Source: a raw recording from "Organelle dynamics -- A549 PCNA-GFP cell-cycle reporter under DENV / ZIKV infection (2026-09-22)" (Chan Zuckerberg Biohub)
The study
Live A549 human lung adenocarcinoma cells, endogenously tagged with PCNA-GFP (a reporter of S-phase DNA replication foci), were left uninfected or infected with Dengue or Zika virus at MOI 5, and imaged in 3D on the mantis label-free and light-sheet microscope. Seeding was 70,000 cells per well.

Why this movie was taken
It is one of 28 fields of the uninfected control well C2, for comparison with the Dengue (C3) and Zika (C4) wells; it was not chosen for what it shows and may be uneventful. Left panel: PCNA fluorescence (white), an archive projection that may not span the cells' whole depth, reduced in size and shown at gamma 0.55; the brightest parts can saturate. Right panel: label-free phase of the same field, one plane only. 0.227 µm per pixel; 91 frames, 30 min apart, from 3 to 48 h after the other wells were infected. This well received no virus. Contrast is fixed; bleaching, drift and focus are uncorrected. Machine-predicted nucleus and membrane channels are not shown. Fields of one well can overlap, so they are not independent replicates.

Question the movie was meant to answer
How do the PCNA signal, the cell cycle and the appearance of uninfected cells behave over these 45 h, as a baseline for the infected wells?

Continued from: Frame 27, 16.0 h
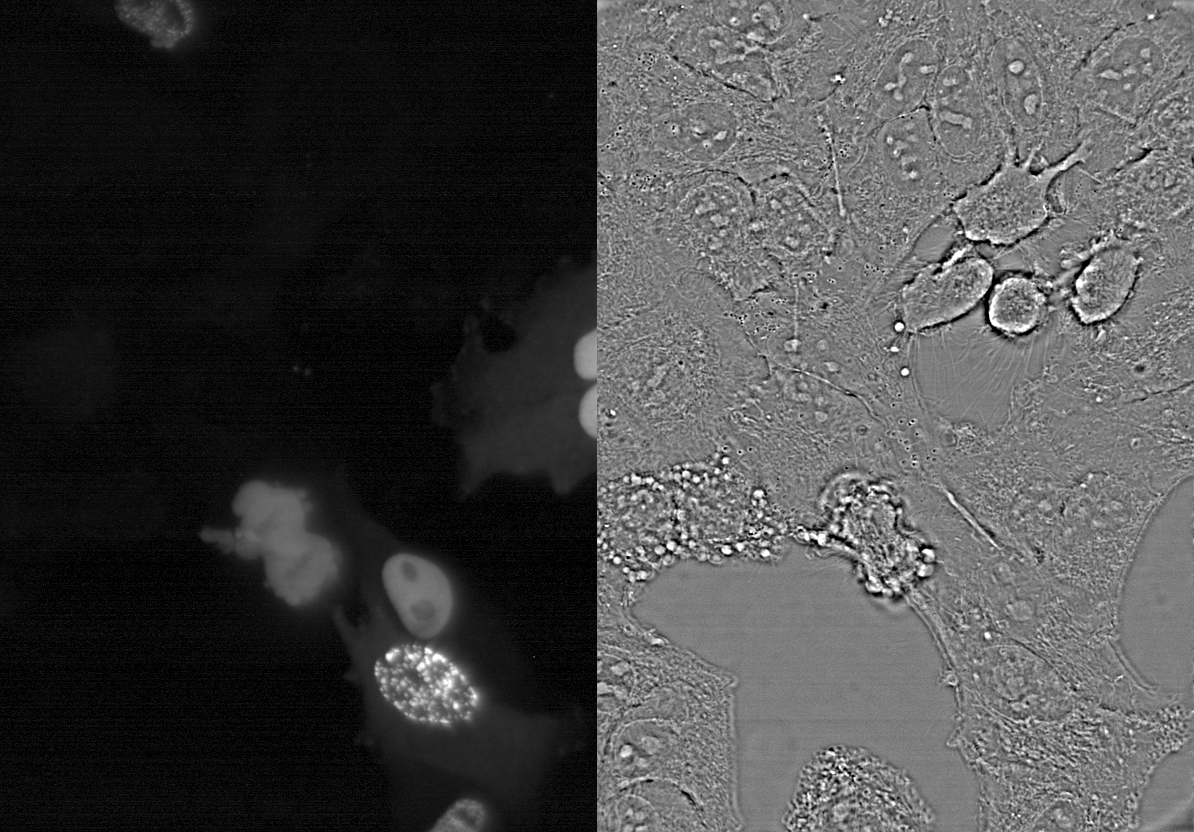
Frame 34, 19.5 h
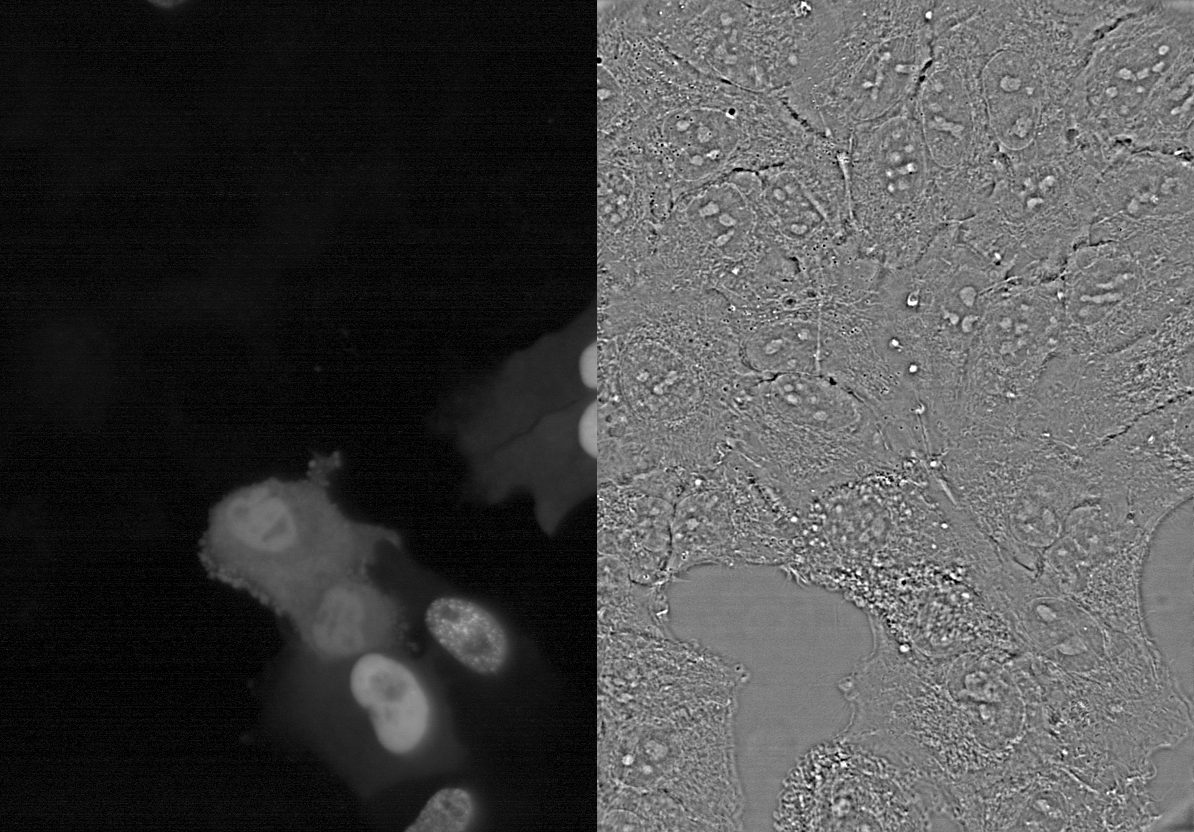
The first tracked division ends in two daughters, and two other labelled cells switch replication state. The daughters bleb at 16.5 h and flatten from 17.0 h. By 18.0 h nuclei with dark nucleoli are visible again, so their envelopes have re-formed, although much PCNA still lies in the cytoplasm, probably because re-import is slow. Their cytoplasms overlap or remain joined, so final abscission is unproven.

The elongated cell finishes S phase abruptly: large late foci at 16.5 h give way to nearly smooth PCNA by 17.0 h, as clamps unload. Its S phase lasted at least 13.5 h, and its G2 has already outlasted the first cell's.

The smooth nucleus beside it gains fine foci between 18.5 and 19.0 h, entering S phase about 3 h after its possible sister. Its long smooth period was therefore G1, of at least 15.5 h.

The four unlabelled bodies re-spread by 16.5 h, supporting division, and cells close the gap they left.

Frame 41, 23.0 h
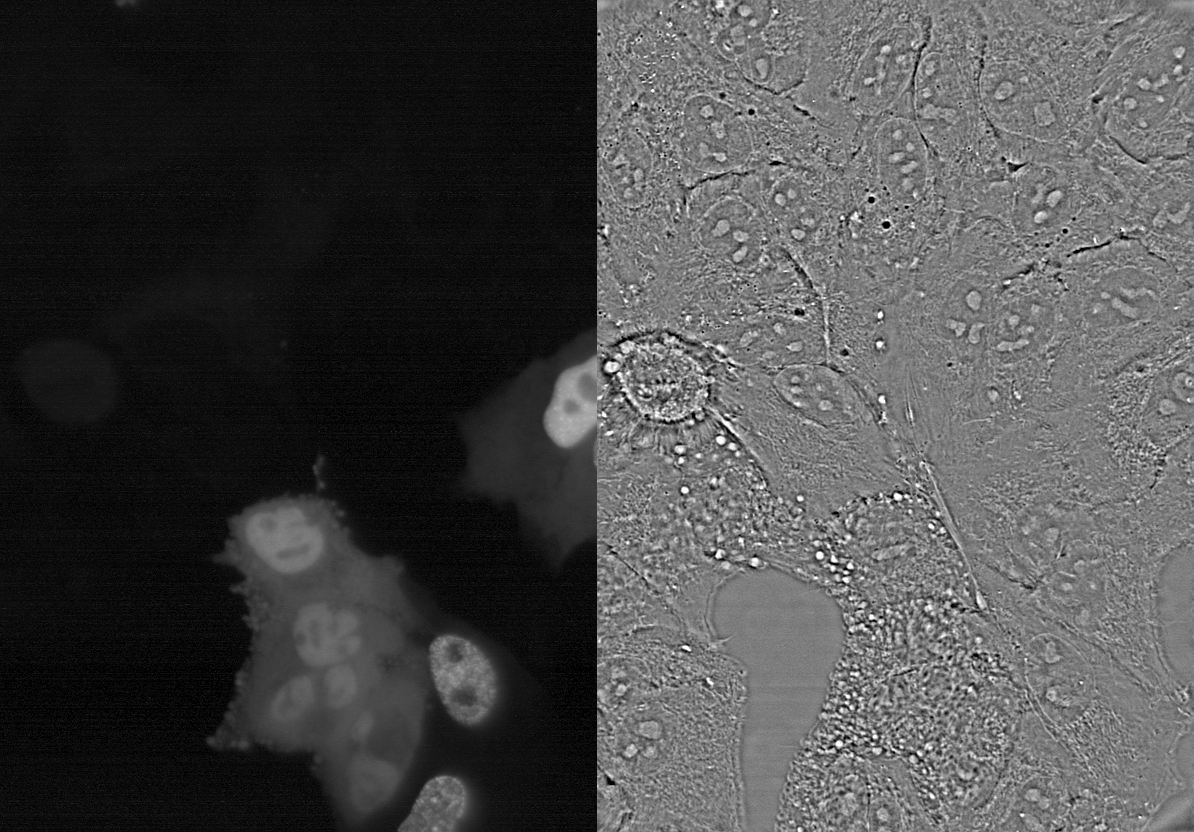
The elongated cell divides after a longer G2 than the first: its PCNA stays smooth from 17.0 to 20.5 h, then fills a rounded cell at 21.0 h, showing envelope breakdown. G2 therefore lasted about 4 h. By 22.0 h two daughter nuclei are re-forming, and by 23.0 h both daughters have spread. Each nucleus is drawn into a dumbbell at 22.5 h and looks two-part by 23.0 h. In the lower daughter a small body lies clear of the main nucleus, so nuclear fragmentation, perhaps after faulty segregation, is likely there.

The first daughters' nuclei remain smooth, consistent with G1, yet much PCNA is still cytoplasmic about 7 h after cytokinesis. The upper daughter's nuclear signal has risen by about a fifth since 19.5 h, so slow re-import could still be under way; altered import or a leaky envelope is also possible. Both replicating nuclei keep granular PCNA around dark nucleoli, without late-S clusters.

At the left edge, a flat cell rounds up between 22.5 and 23.0 h, with retraction fibres and a central band resembling a metaphase plate. A faint glow fills it, which could be weak reporter expression or just autofluorescence in a thicker, rounded cell. Spreading neighbours narrow the bare gap.

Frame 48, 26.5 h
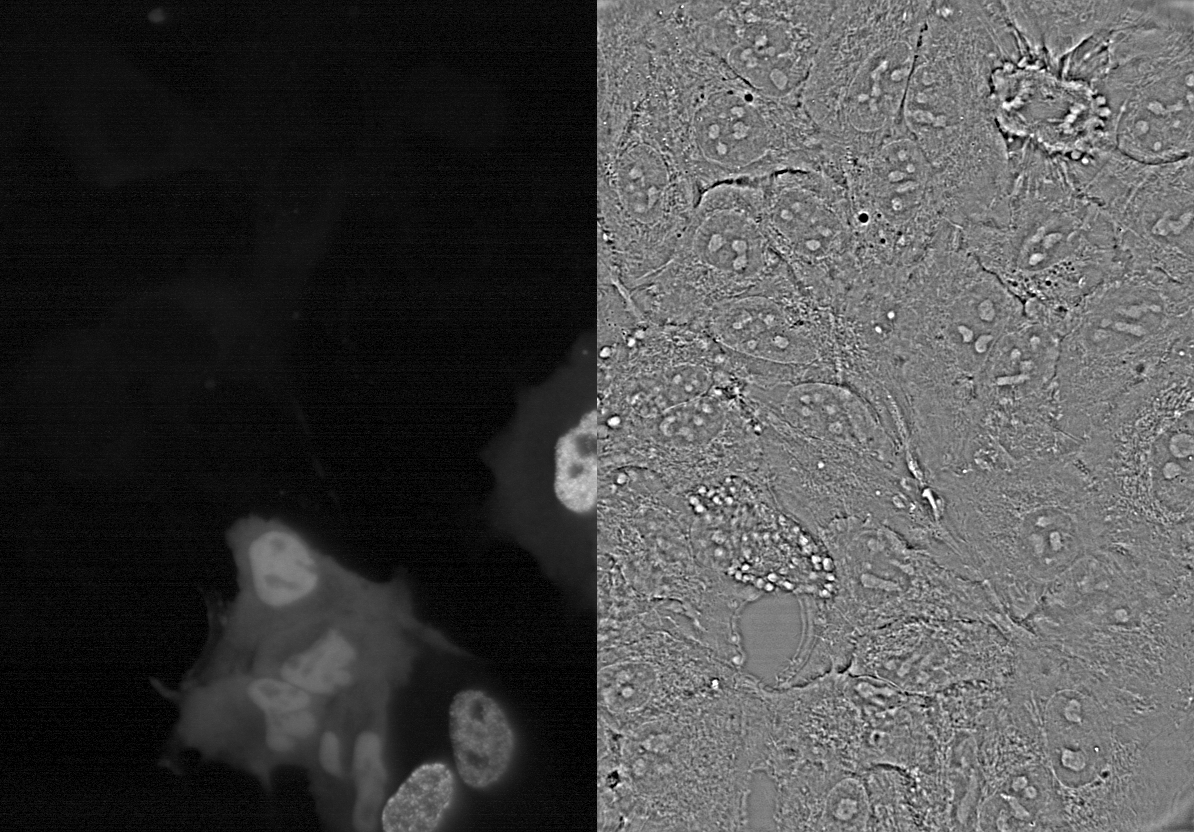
A third labelled cell is seen to start replicating. The right-edge nucleus is almost smooth at 23.0 h but filled with bright foci by 23.5 h, so PCNA loaded onto DNA within about 30 min, and it stays densely granular thereafter. A second nucleus at that edge, across a thin seam between the two cells, gains granules at the same time, so these may be sisters in step. The two earlier replicating nuclei remain in S phase without clear late clusters. All the daughters of the tracked divisions stay smooth, consistent with G1. About 10.5 h after cytokinesis the first pair still holds cytoplasmic PCNA, although in the upper daughter the nucleus-to-cytoplasm ratio has risen from about 1.5 at 19.5 h to 2.7, as slow re-import would give. In the second pair, the lower daughter's small nuclear body remains separate from its main nucleus.

The left-edge cell divides: two granular bodies at 23.5 h re-spread from 24.0 h, supporting my metaphase reading. At the upper right, an unlabelled cell rounds up between 26.0 and 26.5 h with retraction fibres, probably in mitosis.

One of the elongated cell's daughters reaches across the bare gap by 25.0 h, splitting it, and neighbours continue closing it. Above the gap, a vesicle-rich cell becomes compact by 26.5 h; early rounding or stress are both possible.

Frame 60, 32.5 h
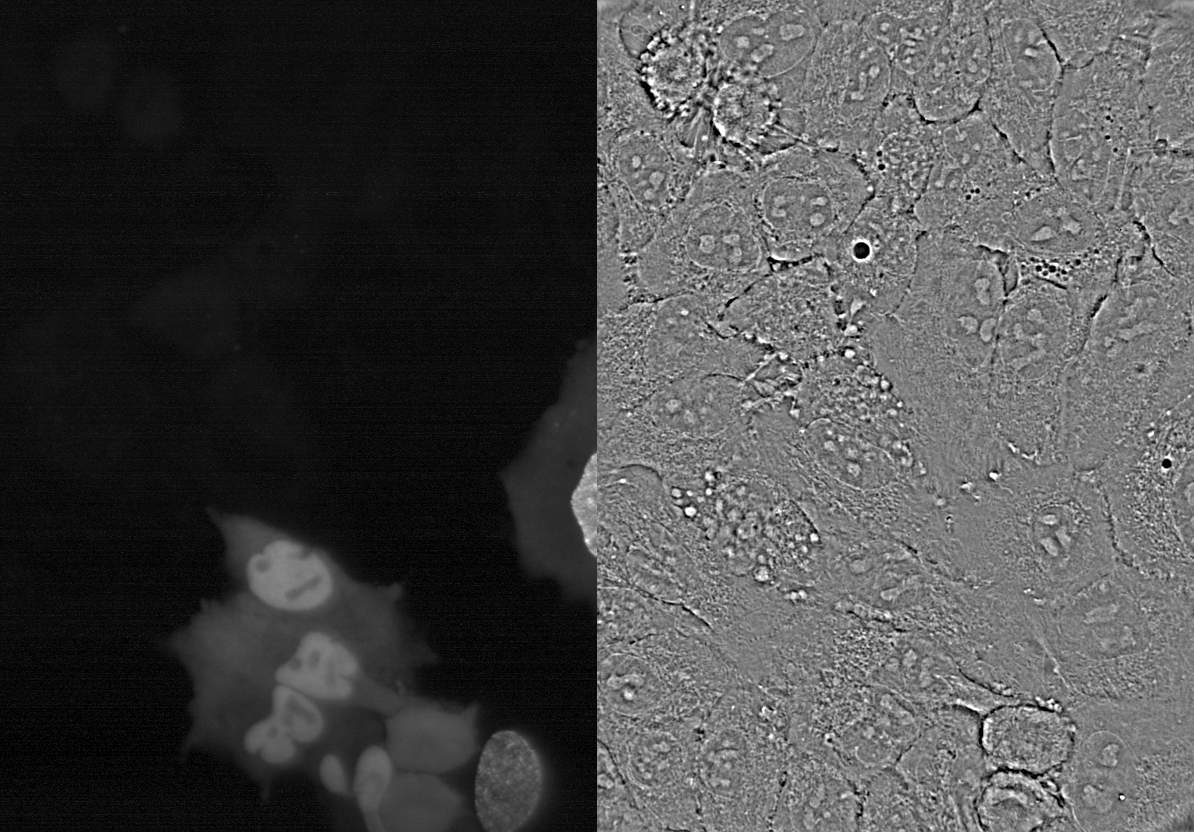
Another labelled cell completes the cycle. The nucleus that entered at the bottom edge already replicating at about 14.0 h shows large late-S foci at 28.5 h, so its S phase lasted at least 14.5 h. It becomes smooth by 29.5 h as clamps unload, PCNA fills a rounded cell at 32.0 h, and two bodies lie there at 32.5 h, so it has just divided. Its G2 lasted roughly 2-3 h, between those of the first two cells. The oval nucleus beside it, which entered S phase near 19.0 h, remains finely granular. The right-edge nucleus is still replicating, although it is now mostly outside the field. The older daughters stay smooth, the first pair for about 16.5 h, with their lobes and cytoplasmic PCNA persisting.

Cells close the last large gap by 28.5 h, yet division continues in the crowded layer. Unlabelled cells round near the top at 27.5 and 29.5 h, the second becoming a blebbing pair by 30.0 h; others round at the lower left at 29.0 and 31.0 h and centrally at 31.5 and 32.0 h; and a pair blebs at the upper left by 32.5 h. The vesicle-rich cell never rounds up and looks more spread at 32.5 h, so its compaction was probably not mitotic entry.

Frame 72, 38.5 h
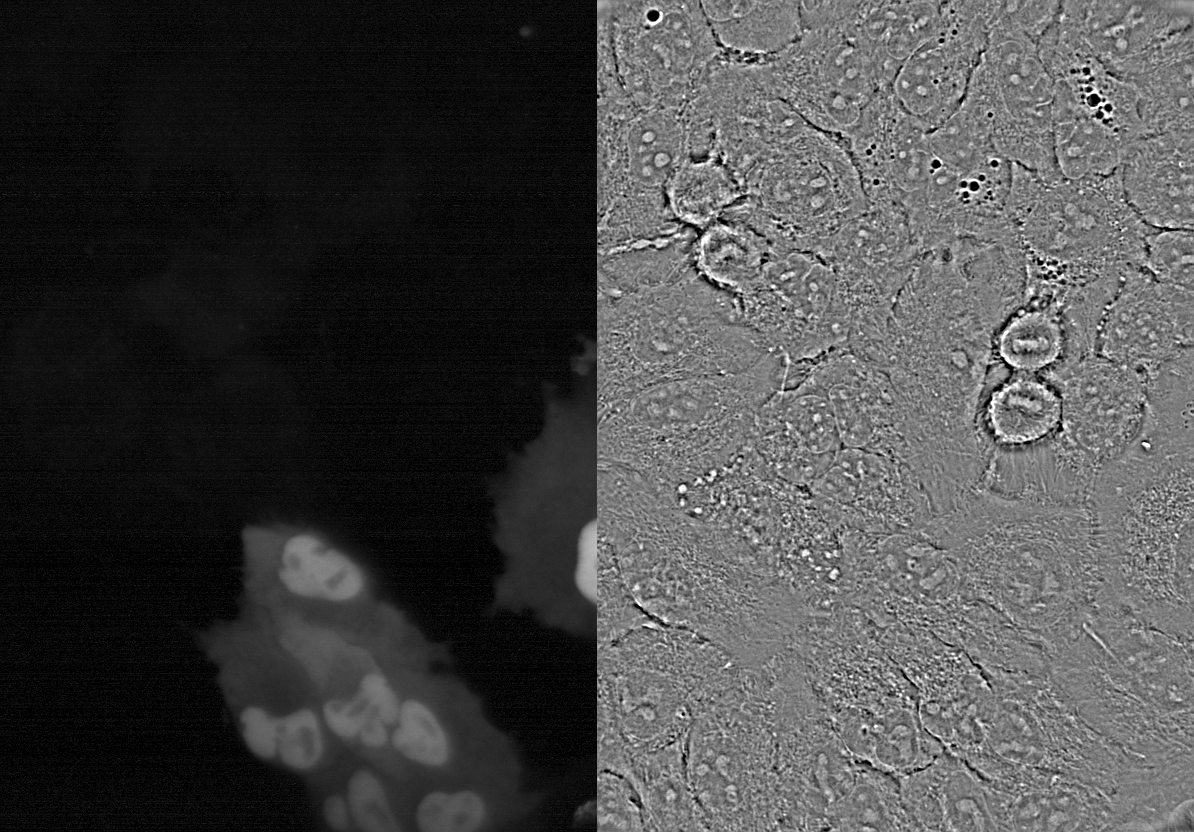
The right-edge cell completes the first S phase seen from start to finish. Its foci coarsen into large late-S clusters by 35.5 h, then clear almost entirely by 36.5 h as clamps unload, so replication took about 13 h; it has not divided since, consistent with G2. The persistently granular oval nucleus still shows foci in the part left in view at 38.5 h, at least 19.5 h after entry, so S-phase length varies widely.

The two PCNA-filled bodies re-form nuclei with dark nucleoli by 33.5 h and spread, confirming division. The older daughters still do not start replicating: the first pair is about 22.5 h past cytokinesis, suggesting prolonged G1 or arrest. They also differ from the right-edge cell in PCNA distribution: its nucleus is about ten times brighter than its cytoplasm, whereas theirs are only two to four times brighter. Whether that difference contributes to the delay is unknown.

Crowding has not stopped unlabelled neighbours. A cell in the centre contracts at 35.0 h and is a pair at 35.5 h, and one on the right rounds by 37.5 h and is a pair by 38.0 h. By 38.5 h two further rounded pairs appear; the right one's parallel chromatin-like bands, lying across the axis between its bodies, suggest telophase.

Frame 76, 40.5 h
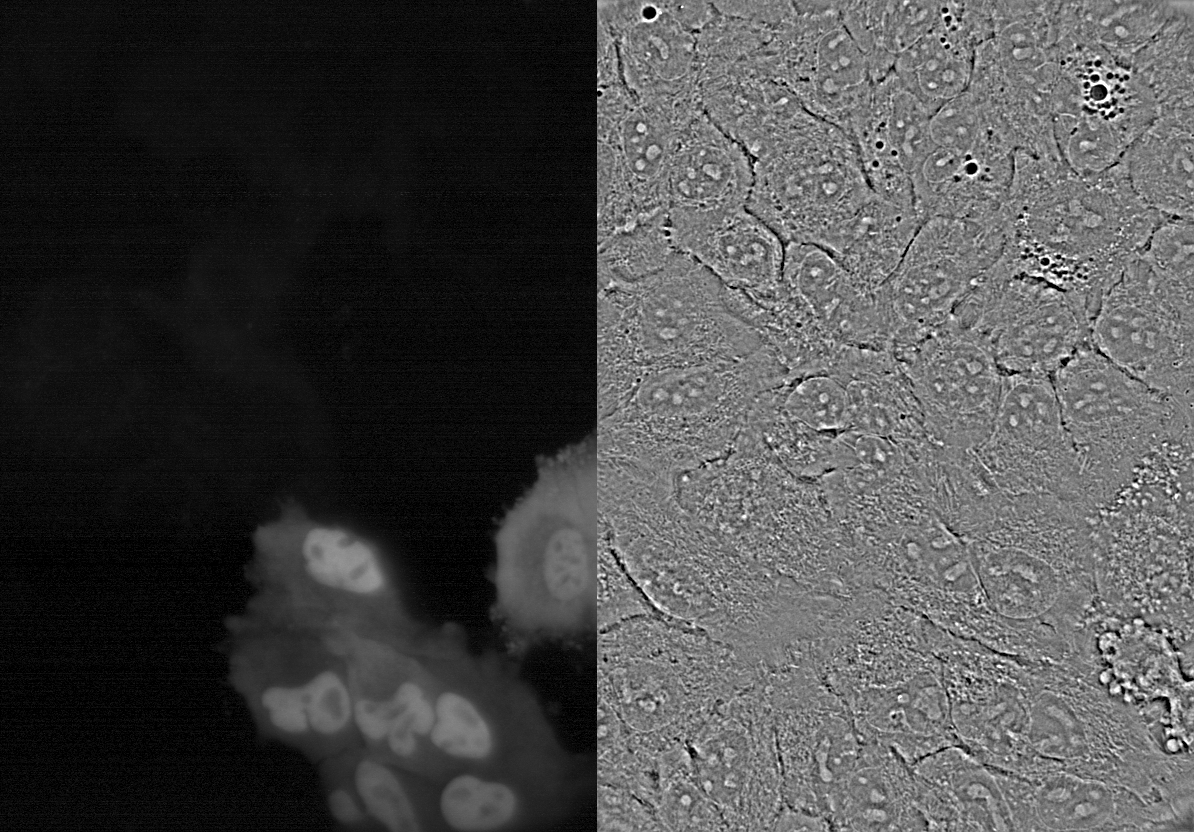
The right-edge cell enters mitosis, the first labelled cell followed from S-phase entry through G2 into division. Its PCNA is still nuclear at 39.0 h as its margin draws in, then fills a round cell at 39.5 h, showing envelope breakdown. By 40.0 h a nucleus is re-forming in a blebbing, re-spreading cell, so the envelope was open for under an hour. G2 lasted about 2.5-3 h. Its sister is probably beyond the field edge. Cytoplasmic PCNA at 40.5 h is still about three times its level before mitosis, consistent with gradual re-import.

Both unlabelled pairs flatten by 39.0 h, supporting division. A cell between them contracts to a tapered body on retraction fibres at 39.0 h, becomes two by 39.5 h and re-spreads by 40.0 h. Below the right-edge cell, a cell without clear PCNA signal has drawn into a smooth, rounded outline at 40.0 h and is blebbing with a waist at 40.5 h. That order fits rounding followed by cytokinesis better than death.

The older daughters remain smooth, the first pair about 24.5 h after cytokinesis, extending their prolonged G1 or arrest.

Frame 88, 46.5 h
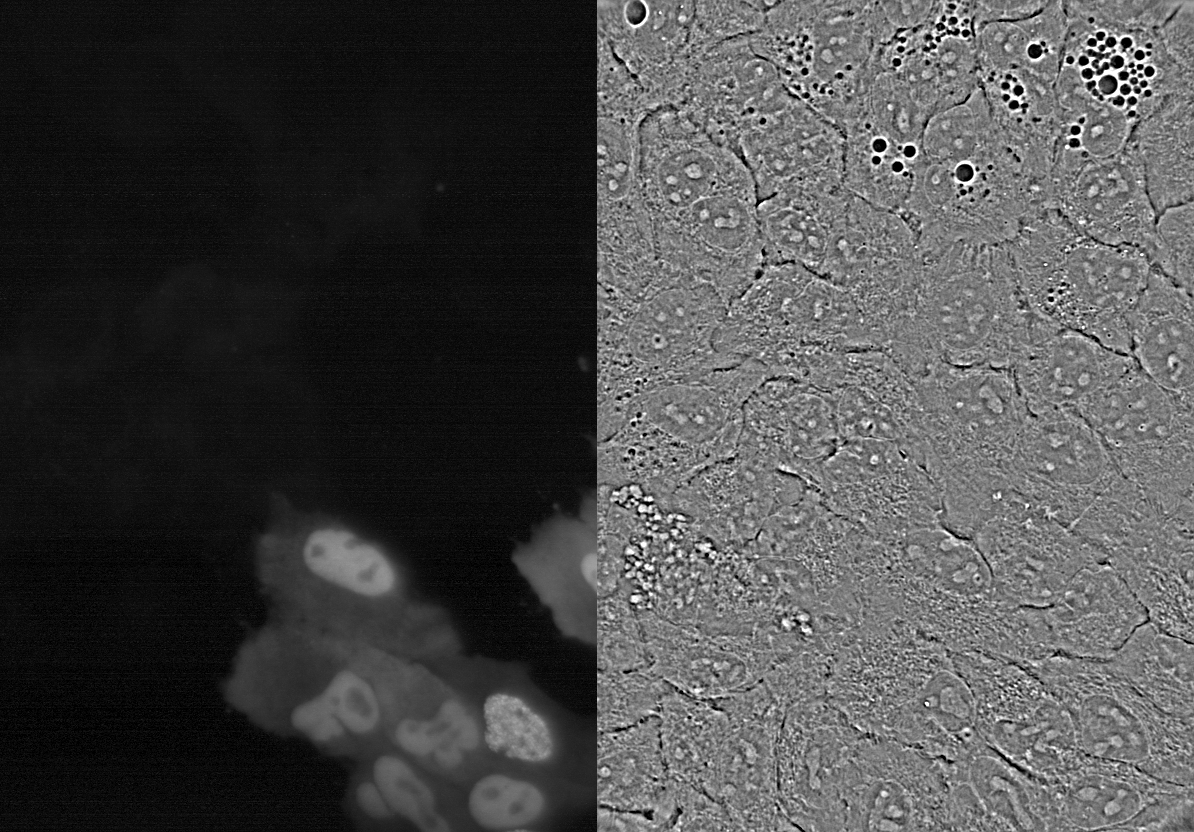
One more labelled cell enters S phase, even in the crowded layer. Its oval nucleus, right of the lobed pair, is faintly textured at 42.5 h and full of bright foci by 43.0 h. By 46.5 h the foci are finer and more evenly spread, as more origins probably fire. It can be followed back to the upper daughter of the pair that formed at 32.5 h, so its G1 lasted about 10-10.5 h; its sister is still smooth. It started replicating with much PCNA still in its cytoplasm, so that distribution does not itself block S phase. The lobed nuclei still do not replicate.

Unlabelled neighbours keep dividing. Two round up at 41.5 h and are pairs by 42.0 h; more round by 43.5 h, when one pair is separating on retraction fibres, and another pair forms at the lower left at 45.5 h. The faint glow in flat neighbours is dimmer over nuclei than cytoplasm, so it is probably autofluorescence rather than weakly expressed PCNA. Blebs then dot re-spreading cells, and the blebbing cell of 40.5 h has flattened by 41.5 h, supporting mitotic exit.

Cells toward the top fill with larger, more numerous spherical inclusions, whose imaged area about triples between 43.0 and 45.5 h. Their contrast, opposite to dense nucleoli, suggests fluid-filled vacuoles more than lipid droplets. Vacuolation here therefore needs no virus, a caution for reading infected wells.

